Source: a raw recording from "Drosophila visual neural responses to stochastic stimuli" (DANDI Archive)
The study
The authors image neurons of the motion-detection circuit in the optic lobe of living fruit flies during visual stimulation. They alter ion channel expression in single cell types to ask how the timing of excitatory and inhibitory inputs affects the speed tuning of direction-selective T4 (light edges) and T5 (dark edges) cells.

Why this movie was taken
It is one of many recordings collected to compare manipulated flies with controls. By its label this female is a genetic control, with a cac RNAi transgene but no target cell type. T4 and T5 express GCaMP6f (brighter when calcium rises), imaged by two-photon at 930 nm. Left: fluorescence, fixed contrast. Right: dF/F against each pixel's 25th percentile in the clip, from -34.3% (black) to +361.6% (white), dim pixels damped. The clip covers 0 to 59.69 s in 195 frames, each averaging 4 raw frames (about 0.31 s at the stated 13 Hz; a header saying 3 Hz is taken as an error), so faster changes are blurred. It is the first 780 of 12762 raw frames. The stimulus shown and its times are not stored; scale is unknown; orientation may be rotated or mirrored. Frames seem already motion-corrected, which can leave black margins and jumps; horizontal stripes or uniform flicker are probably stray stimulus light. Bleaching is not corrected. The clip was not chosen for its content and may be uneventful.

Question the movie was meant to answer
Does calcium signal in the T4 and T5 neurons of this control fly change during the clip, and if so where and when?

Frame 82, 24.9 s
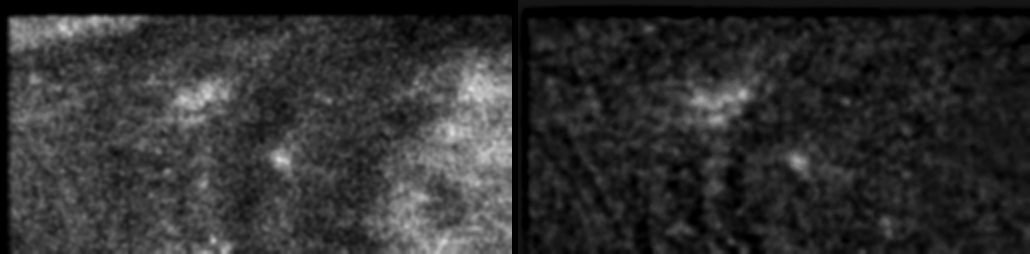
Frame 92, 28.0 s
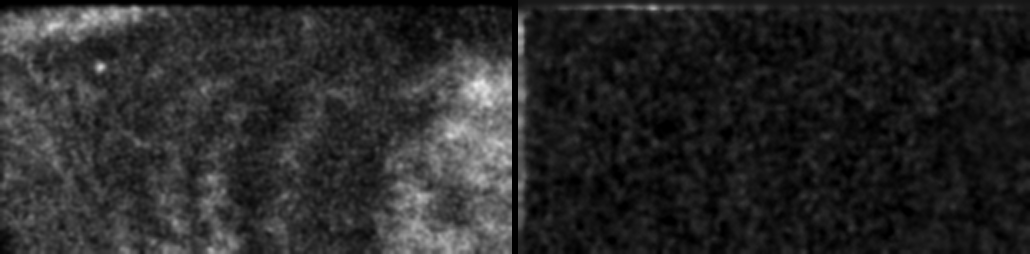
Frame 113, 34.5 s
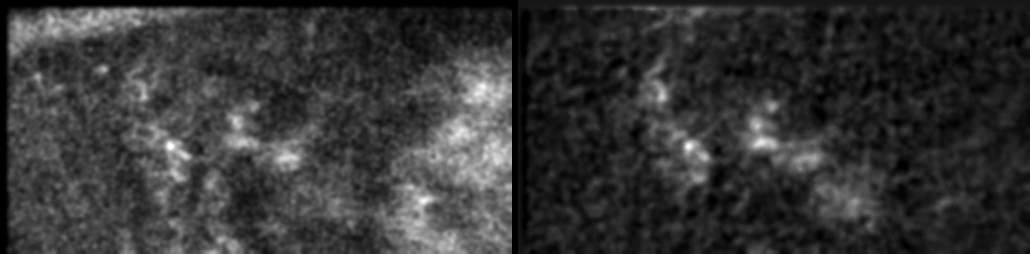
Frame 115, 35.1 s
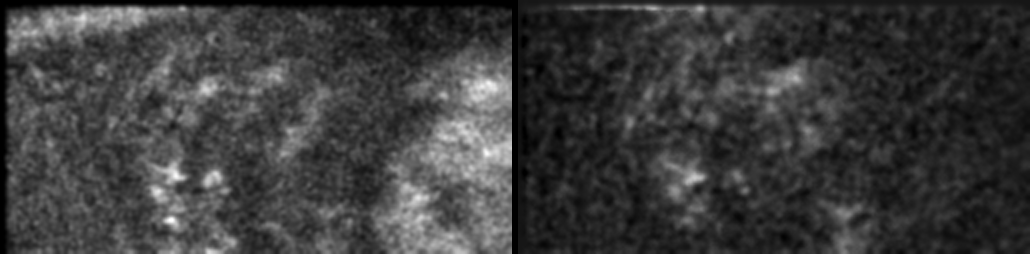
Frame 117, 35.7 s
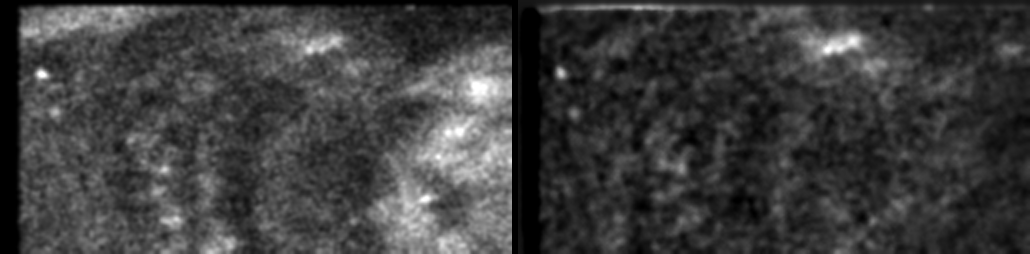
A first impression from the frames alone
One compact site appears to be active in three successive responses, in both light phases, with a different role each time. Seen: the off-course compact focus at 24.9-25.5 s, the focus on the row toward the dense mass at 34.5 s, and the saturated wedge at 46.8 s occupy nearly the same place. It joins late in the second response, is one element of a row in the third, and leads the fourth. The notes treated these as separate foci. Repeated return to one spot argues against chance focus drift. Activity during both falling and rising screen light would need mixed T4 and T5 processes there, as in a lobula plate layer where both types with the same preferred direction terminate (established anatomy). The change from late to leading would follow if the stimulus came from different directions (inference).

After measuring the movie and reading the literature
Same fly brain spot answers opposite edge sweeps
One small patch of motion-detecting nerve endings lit up in three of four responses, late in one and first in another, probably because edges crossed the fly's view first one way and then the other; repeated activity at the same places is common in two of four other flies.

What cannot be tested comes first: the clip has no stimulus log, one sweep of each kind, no layer marker and 0.31 s bins. Edge direction, polarity and cell type are inferred.

The lobula plate holds the endings of T4 cells, which report moving light edges, and T5 cells, which report moving dark edges. The first reader saw one small site return in three responses with a different place in the order each time. It does so in 3 of 4 responses. After registration the focus lies at (79,143), (78,140) and (79,144) in frames 83, 113 and 152. Its core rises to 16, 13 and 23 times noise and is silent in the first response, with little dependence on registration. Triple overlap exceeds shifted-mask chance, 180 against 13 pixels, p about 0.001. The shape is not identical: under half of the final wedge is active in responses 2 and 3, and response 3 correlates weakly with the others. Stray light falls, rises and falls.

The site is later than 88% of other active pixels in response 2, 36% in response 3 and 9% in response 4. Reversed edge sweeps would explain this. Reversal of peak order between responses 1-2 and 3-4 is clear in 2 of 5 movies (4 of 4 comparisons each), consistent in 2 (main, 3 of 4; rec_15983222, 1 of 1) and contradicted in rec_15982905 (1 of 4). On the site's own arc, activity travels up the image in responses 3 and 4 (-0.88, -0.99). Downward travel in response 2 is weak (+0.54 over a short stretch): higher points on that arc stay silent, so the site is late only relative to another arc. Response 1 has the order of response 2 yet misses the site. Reversal is therefore probable, not shown.

Activity in both light phases suggests T4 and T5 processes within the same pixels, as layer anatomy predicts. A single shared preferred direction is not supported, because both dark-phase responses, inferred to be opposite sweeps, drive the core. Mixing of layers or columns, or an oblique preferred axis, is untested.

Repetition is ordinary: other patches in this movie recur three times, and 47% and 27% of responding pixels do so in 2 of 4 other movies; one shows none and one is too noisy to count. The nearest paper opened, PMC5582866, reports same-direction T4 and T5 in shared layers with selectivity near 0.8; PMC8769539 discards pixels of mixed light/dark preference. Nothing established here is new. The source paper could not be opened. Averaging cannot have co-located the foci, but the short excerpt limits every count of responses.

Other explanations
1. Neighbouring terminals sharing pixels (columns, or adjacent layers with opposite tuning): about 60%, compatible with the best explanation. For: partial overlap with response 3; the core answers both dark-phase sweeps (16 and 23 SD), unlike the selectivity near 0.8 reported within layers. Untested: no layer marker. 2. Terminals whose preferred axis is oblique or at right angles to the sweeps: about 25%; untested without directions. 3. Only part of the visual field or different stimuli in each response, so order does not reflect reversal: about 15-20%; favoured by the silent response 1 core and by rec_15982905. 4. Motion or stray light: under 3%; same result under three registrations, local, core silent in response 1 when stray light is as high or higher. 5. Chance overlap: about 3%; p about 0.001. 6. A special hub site: under 5%; other main-movie patches also recur in three responses, e.g. (43,102) in 1-3, and recurrence is widespread in 2 of 4 other movies.

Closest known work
Nearest: PMC5582866 (passages opened): T4 and T5 subtypes project by preferred direction to one of four lobula plate layers, and ON and OFF edges give direction selectivity of about 0.8 within layers. Same: light and dark edge responses in one layer. Differs: here one compact core answers both dark-phase sweeps. PMC8769539 (passages opened): GCaMP6f in T4/T5 terminals, ON and OFF edges, retinotopic tuning maps; pixels with a contrast selectivity index not above 0.2 are discarded, so mixed pixels are expected. Differs: averaged repeats, known directions. PMC5047565 (passages opened): regions of T4/T5 terminals active for different directions partly overlap; gratings, not edges. Left as new: nothing established; only this site's single-trial order.

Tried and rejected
Residual motion: whole-field, dense-mass and no registration agree. Chance: shifted masks; a stricter pixel threshold also exceeds its null, 258 px in three or more responses against a 95th percentile of 169. Stray light: ambient subtracted; core silent in response 1. Uniqueness: rejected. Quiet window, frames 92-104, false-positive pixels: 0 main, 31 rec_15982399, 66 rec_15982299, 0 rec_15983222, 503 rec_15982905. Could the file processing produce it? Averaging of 4 raw frames blurs order below 0.31 s but cannot place three foci together; 1 px smoothing could slightly enlarge overlap; the change panel's baseline and clipping affect size, not place, and the region trace came from the fluorescence panel. A 60 s excerpt gives one sweep of each kind, so the three-of-four count may be an excerpt effect; the remaining 11,982 raw frames were not available.

